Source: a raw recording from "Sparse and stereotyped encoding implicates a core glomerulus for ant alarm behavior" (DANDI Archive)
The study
The authors image odour-evoked calcium responses in the antennal lobe, the brain's first smell centre, of living clonal raider ants (Ooceraea biroi), using alarm pheromones, general odorants and a paraffin oil control. They ask how alarm pheromones are represented across glomeruli and how alike this is between individuals.

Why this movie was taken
It is one of many recordings, from the unilateral alarm pheromone set. A worker, 92-99 days into adulthood, expresses GCaMP6s (brighter when calcium rises) in olfactory sensory neurons, whose axons end in the glomeruli. 12% 4-methyl-3-heptanone was given from 2.3 to 7.3 s. Two-photon imaging of the right lobe; up is lateral, right is anterior, though the picture may be rotated or mirrored. 40 volumes, about 1.2 s apart, 0-47.18 s; 0.385 µm per pixel. Left: fluorescence, dim planes brightened. Right: rise over the first two volumes, black 0% or less to white +150%; falls are not shown. Both are maximum projections of 8 planes, 15 µm apart (35-140 µm deep), so depth is lost and planes between are missing. Sideways movement was corrected; drift in depth or tissue movement can give speckle, patches or bright edges. The clip was not chosen for its content.

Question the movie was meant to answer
Does fluorescence in the antennal lobe change around the odour pulse and, if so, where, when and for how long?

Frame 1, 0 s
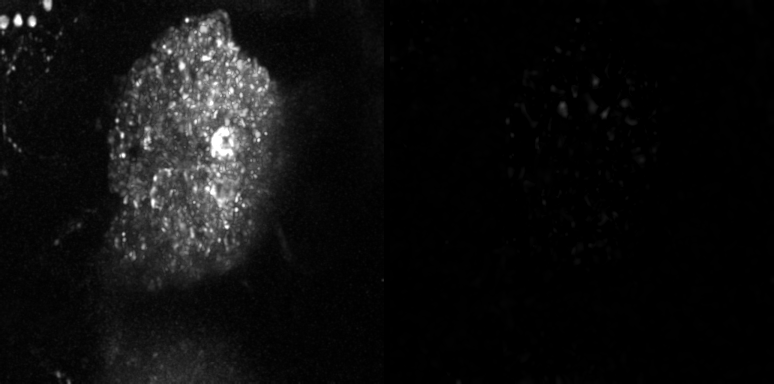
The antennal lobe is at rest, about two seconds before the alarm pheromone arrives. Olfactory sensory neurons in the antenna send their axons here, and in insects generally, neurons with the same receptor converge on the same glomerulus. There they pass their signal to projection neurons and local interneurons, which are unlabelled in this ant. When an odorant opens receptor channels, spikes travel down the axons and calcium enters the terminals, so GCaMP6s reports the sensory input rather than the lobe's output. Clonal raider ants have around 500 glomeruli, and the experiment asks which of them 4-methyl-3-heptanone recruits.

Sensory axons fill the lobe with fine, bright puncta, probably terminals and axon segments, and overlapping planes blur most glomerular borders. One glomerulus stands out as an intense, incomplete ring with a darker centre, which would fit terminals packed around its rim; a fainter outline toward the medial side may be another. Brightness at rest could reflect dense axons, strong GCaMP expression or high resting calcium, so it does not mark an odour response. The rise map shows only scattered specks. This volume is part of its own baseline, so these are most likely noise or slight movement, with no glomerulus-sized activation.

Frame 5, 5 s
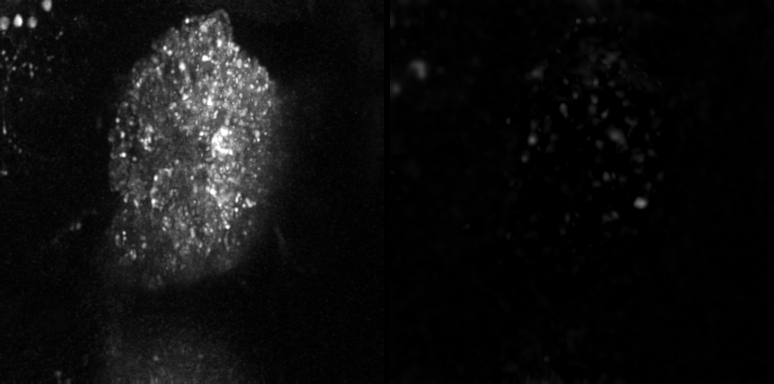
The antennal lobe shows no clear glomerular response in the first 2.5 s of the pheromone pulse. That delay is normal for this preparation, where calcium responses are typically detected only after the first five volumes [PMC11265976]. The clearest early signal lies outside the lobe: two beads on a sparse labelled process posterolateral to it light up within one volume at 5 s, while neighbouring beads keep their places. A sudden rise without displacement points to calcium entering that process. A matching rise comes at the same moment in two other trials on this ant, so it follows stimulus delivery, though a change in airflow could drive it as well as odour.

Inside the lobe, one small focus on the anterior side appears by 4 s and is brighter at 5 s. It could be calcium in a few axon terminals, but it is a compact clump of puncta that is missing from both other trials, so terminals shifting into an imaged plane are likelier. The tissue probably did move in depth at about 2 s, too soon for odour to act: the ringed glomerulus dims and loses part of its anterior rim, and speckle rises throughout the lobe, then thins by 5 s.

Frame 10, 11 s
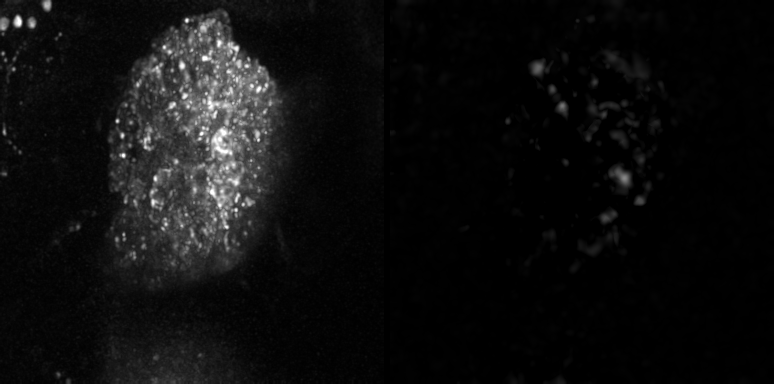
Sensory terminals in at least two places in the lobe probably now respond to the pheromone. One is a compact domain just medial to the ringed glomerulus, which rises about 27% by 6 s and about 60% by 10 s, and is slightly weaker at 11 s. Its bright core is about 5 µm across, smaller than the 11 µm ring, so it may be part of a glomerulus or the slice of one that the planes catch. The other is a patch of branched processes on the posterolateral margin, up about 30% by 6 s and holding at 30-40%. Both sites also brighten from 5-6 s in two other trials on this ant, and sites in corresponding positions brighten in two other ants, which chance tissue movement would not readily produce. Terminals sharing one receptor would rise together like this, and continued growth after 7.3 s could reflect lingering odour, continued firing or slow GCaMP6s kinetics.

The beads outside the lobe fade smoothly over about 4 s, as calcium would clear. The anterior focus dims slightly by 11 s. Most sensory terminals show no comparable rise, so recruitment is sparse.

Movement still contributes: speckle surges at 6 s, and curved streaks and a diffuse patch along the anterolateral edge suggest displaced tissue. The ringed glomerulus does not activate; it has lost at least a quarter of its starting fluorescence.

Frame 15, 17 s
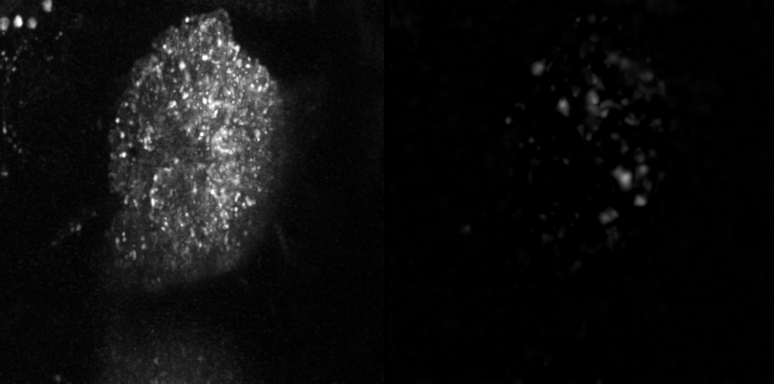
The domain medial to the ringed glomerulus stays active almost 10 s after the pheromone ended, with a rise of 50-65% that is greatest near 15 s and still about 57% at 17 s. Slow GCaMP6s decay alone would usually have dimmed it by now, so the sensory neurons probably keep firing or odour lingers. A plateau like this is seen at the same site in two other trials on this ant and at a corresponding site in two other ants. In Drosophila, some odorants keep a receptor neuron firing for minutes after a half-second pulse [PMC4735300]. A lasting depth shift could still add to the rise here. The posterolateral site also holds at 30-40%.

A new patch in the lateral part of the lobe appears at 12 s and stays. Its onset, nearly 5 s after the pulse, fits displaced tissue better than direct sensory drive. The anterior focus falls until 16 s, then regains its full strength in one volume at 17 s, also unlike a response decay. The ringed glomerulus keeps dimming and is at least a third below its starting fluorescence. Most of the lobe still shows no glomerulus-wide rise.

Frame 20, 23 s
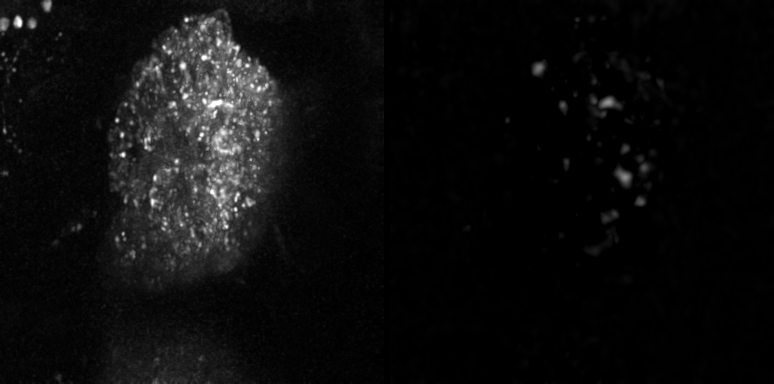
The antennal lobe shows no fresh glomerulus-sized activation 11-16 s after the pheromone ended, and its main response begins to ease. The domain medial to the ringed glomerulus keeps its shape but averages about 50% above baseline, down from about 60% over the previous six seconds, which would fit firing that slowly declines. The posterolateral site fluctuates around 40%.

The lobe as a whole is fading too: its fluorescence is about 18% below the start by 23 s, while the dark surround is unchanged. Bleaching, depth drift or lower resting calcium could each do this. The rise map does not show such falls, and they make any response look smaller and shorter. The ringed glomerulus has lost at least 40% and its rim is now diffuse.

The most conspicuous new signal is a short, sharp arc just lateral to the ringed glomerulus. A faint trace of it was already there; it more than doubles within one volume at 18 s, dips, and is strong again at 23 s. Its thin, curved form and late onset suggest an axon bundle or glomerular rim moved into an imaged plane, although delayed activity in a few axons is possible. A fainter crescent on the medial side probably has the same origin. Meanwhile the lateral patch shrinks and speckle thins, so the tissue may be settling into a new position.

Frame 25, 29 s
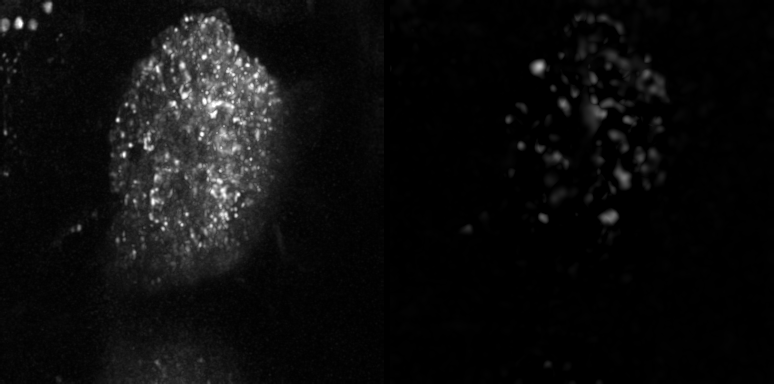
The response medial to the ringed glomerulus is now decaying. Its rise drops from about 50% at 23 s to about 31% by 28 s, when its own fluorescence is back near the starting level in a lobe that has dimmed overall. A rebound to 47% at 29 s comes as rises spread across the lobe, so it is probably movement. In two other trials on this ant the same site also declines slowly, which supports calcium falling as sensory firing wanes.

The lobe shifts in depth again, about 18-22 s after the pheromone ended. Small rises scatter across it at 25 s, ease at 27 s, then return more densely by 29 s, without filling recognisable glomeruli. Over the same volumes the ringed glomerulus loses its clear outline, the anterior focus and the medial crescent vanish, and a separate spot further medial than the responding domain strengthens. Synchronous spontaneous firing could raise calcium in many terminals, but would not erase a glomerulus's shape.

A diffuse wedge beside the sharp arc follows the same rise, dip and rise, while the arc weakens, so both are probably displaced tissue. The posterolateral site more than doubles in one volume at 25 s and then dips and recovers with the speckle, so displacement is now added to whatever response it still carries.

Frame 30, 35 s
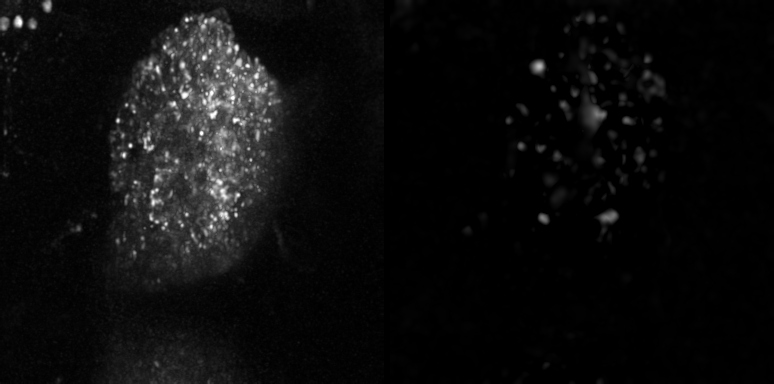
The domain medial to the ringed glomerulus loses most of its remaining signal 22-28 s after the pheromone ended, from about 30% above baseline at 30 s to about 10% at 35 s. Falling calcium in its terminals would do this, and the decline had begun before the depth shift at 25-29 s. That shift could have hastened it, because the ringed glomerulus is no longer recognisable and the puncta around both have changed pattern.

A separate bright spot further medial should not be confused with this domain. It holds at 45-57% and has a tail on its medial side by 33 s that weakens again by 35 s. It was faintly raised at 2 s, before the odour could act, and strengthened only with the later movement, so axons entering an imaged plane explain it better than pheromone input. A small spot posterior to it has the same late onset.

The rest of the lobe settles, with no new glomerulus-wide sensory input. Scattered rises thin mostly between 29 and 33 s, and the sparse labelled processes outside the lobe stay faint. The posterolateral site holds at about 65%, still carrying the step it gained at 25 s, while the diffuse wedge stays raised and strengthens at 35 s.

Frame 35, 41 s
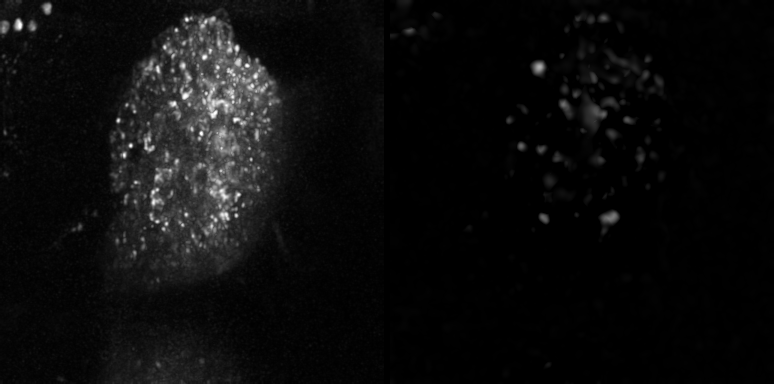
The pheromone-linked domain medial to the ringed glomerulus is now quiet. Its rise is about 10% or less until 38 s and almost nil from 39 s, roughly 32 s after the pulse ended. Its terminals have dimmed by about as much as the lobe as a whole, which is about a quarter below its starting fluorescence, so no calcium rise stands out there any more.

No clear new glomerulus-wide input replaces it, while small tissue shifts continue. The separate, more medial spot stays nearly constant at 50-60%, and its tail only fluctuates; a patch that neither followed the pulse nor decays is most simply displaced tissue. The posterolateral site also stays at 60-65%. It may still hold some calcium, since it remains raised this long in two other trials on this ant, but here its size depends on the earlier shift.

Along the anterolateral edge, a ring-shaped rise becomes fainter and incomplete, and thin streaks appear beside it. Near the diffuse wedge, a small crescent strengthens at 39 s where the sharp arc had been. Axons or glomerular rims sliding through the imaged planes could produce both; so could activity in a few axons. Movement is clearest at 41 s, when the bright round bodies outside the lobe, probably cells, shift slightly and streaks of apparent rise appear at their edges. These need no calcium change at all.

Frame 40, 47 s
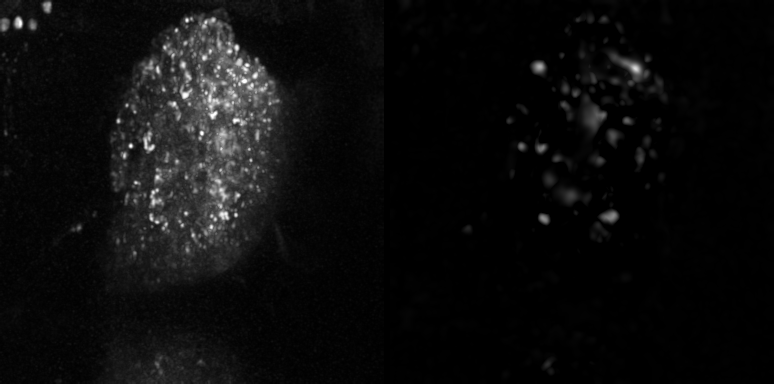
The antennal lobe ends the recording with late, local rises that are unlikely to be direct pheromone drive, since they grow 35-40 s after the pulse. Along the anterolateral edge, the faint streaks gather into a tapered band that brightens at its anterior end from 44 s and is the strongest signal by 47 s, up nearly 90%. An axon bundle sliding into an imaged plane would look like this; a few axons firing spontaneously is the alternative. It is missing or faint in two other trials on this ant, so it is not a regular late effect of the odour. A soft patch in the posteromedial lobe grows from 45 s, and a faint curved outline appears beside the separate medial spot at 46 s, probably also from displaced tissue.

Many persistent patches, including the posterolateral site, dim together at 44 s and recover by 45 s, which fits a brief shared shift better than separate axons changing calcium at once.

The domain medial to the ringed glomerulus, where terminals responded during and after the pulse, shows no rise at all. It remains the lobe's best evidence of pheromone input, because it rose during the pulse and then subsided, while the late patches did neither.

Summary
Olfactory sensory neurons carry antennal signals into the antennal lobe, where in insects generally neurons sharing a receptor converge on one glomerulus. Spikes admit calcium into their terminals, so GCaMP6s reports sensory input. At 0 s the terminals were at rest, with one bright ringed glomerulus. During the pheromone pulse (2.3-7.3 s) most terminals showed no glomerulus-wide rise. A compact domain just medial to the ring rose from 6 s, stood 50-65% above baseline from 8 to 18 s, fell to about 31% by 28 s and was almost gone by 39 s. A posterolateral site also rose from 6 s, to 30-40%. Outside the lobe, two beads on a labelled process flashed at 5 s and faded over about 4 s.

Tissue moved in depth throughout, most strongly at 25-29 s, when the ring lost its outline. A separate, more medial spot and the anterolateral band at 44-47 s are probably movement. The lobe lost about a quarter of its fluorescence over the recording, which the rise map does not show.

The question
Yes, probably, at a few sites. The domain medial to the ring rose 3-4 s after odour onset, peaked near 15 s, halved by about 27 s and faded by 39 s. It recurred in two other trials on this ant, one at 48%, and corresponding sites rose in two other ants; there too it outlasted the pulse, halving at roughly 20-35 s. The delay and sparseness agree with other work on this ant, where 4-methyl-3-heptanone activated a median of 2-4 glomeruli [PMC11265976]. The posterolateral site is a second probable input, with the same onset and recurrence, but its later course is unreliable because it jumped with the movement at 25 s. Duration remains approximate, since depth shifts and overall dimming change both signals. No oil control was compared, so effects of airflow are not excluded. Widespread activation is not seen, although planes between those imaged are missing.

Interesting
1. The ringed glomerulus loses at least a quarter of its fluorescence by 11 s and about half by 30 s. It also dims in two other trials on this ant, yet starts every trial brighter than it ends any, so permanent bleaching is unlikely. Dimming is already visible at 2 s, before the responses elsewhere, so a depth drift that recurs in each trial, or falling resting calcium, is likelier than odour-driven inhibition (moderate confidence). Finer depth sampling, a calcium-insensitive marker and trials without odour would separate these.

2. The beads that flash at 5 s belong to a process outside the lobe, and a matching rise comes on cue in two other trials. This is probably calcium, because the beads brighten in place and fade smoothly. Sensory neuron somata sit in the antenna, so the process may be a stray sensory axon or another neuron expressing GCaMP. The round bright bodies nearby are unidentified, and the frames do not connect them to it. Oil and air-only trials, with tracing of the process, would test whether it detects odour or airflow.

3. The main response outlasts a 5 s pulse by 20 s or more. Prolonged receptor activation, known for some odorants in Drosophila [PMC4735300], or lingering pheromone could extend an alarm signal (moderate confidence). A photoionisation detector measuring odour clearance, with antennal recordings, would separate these.

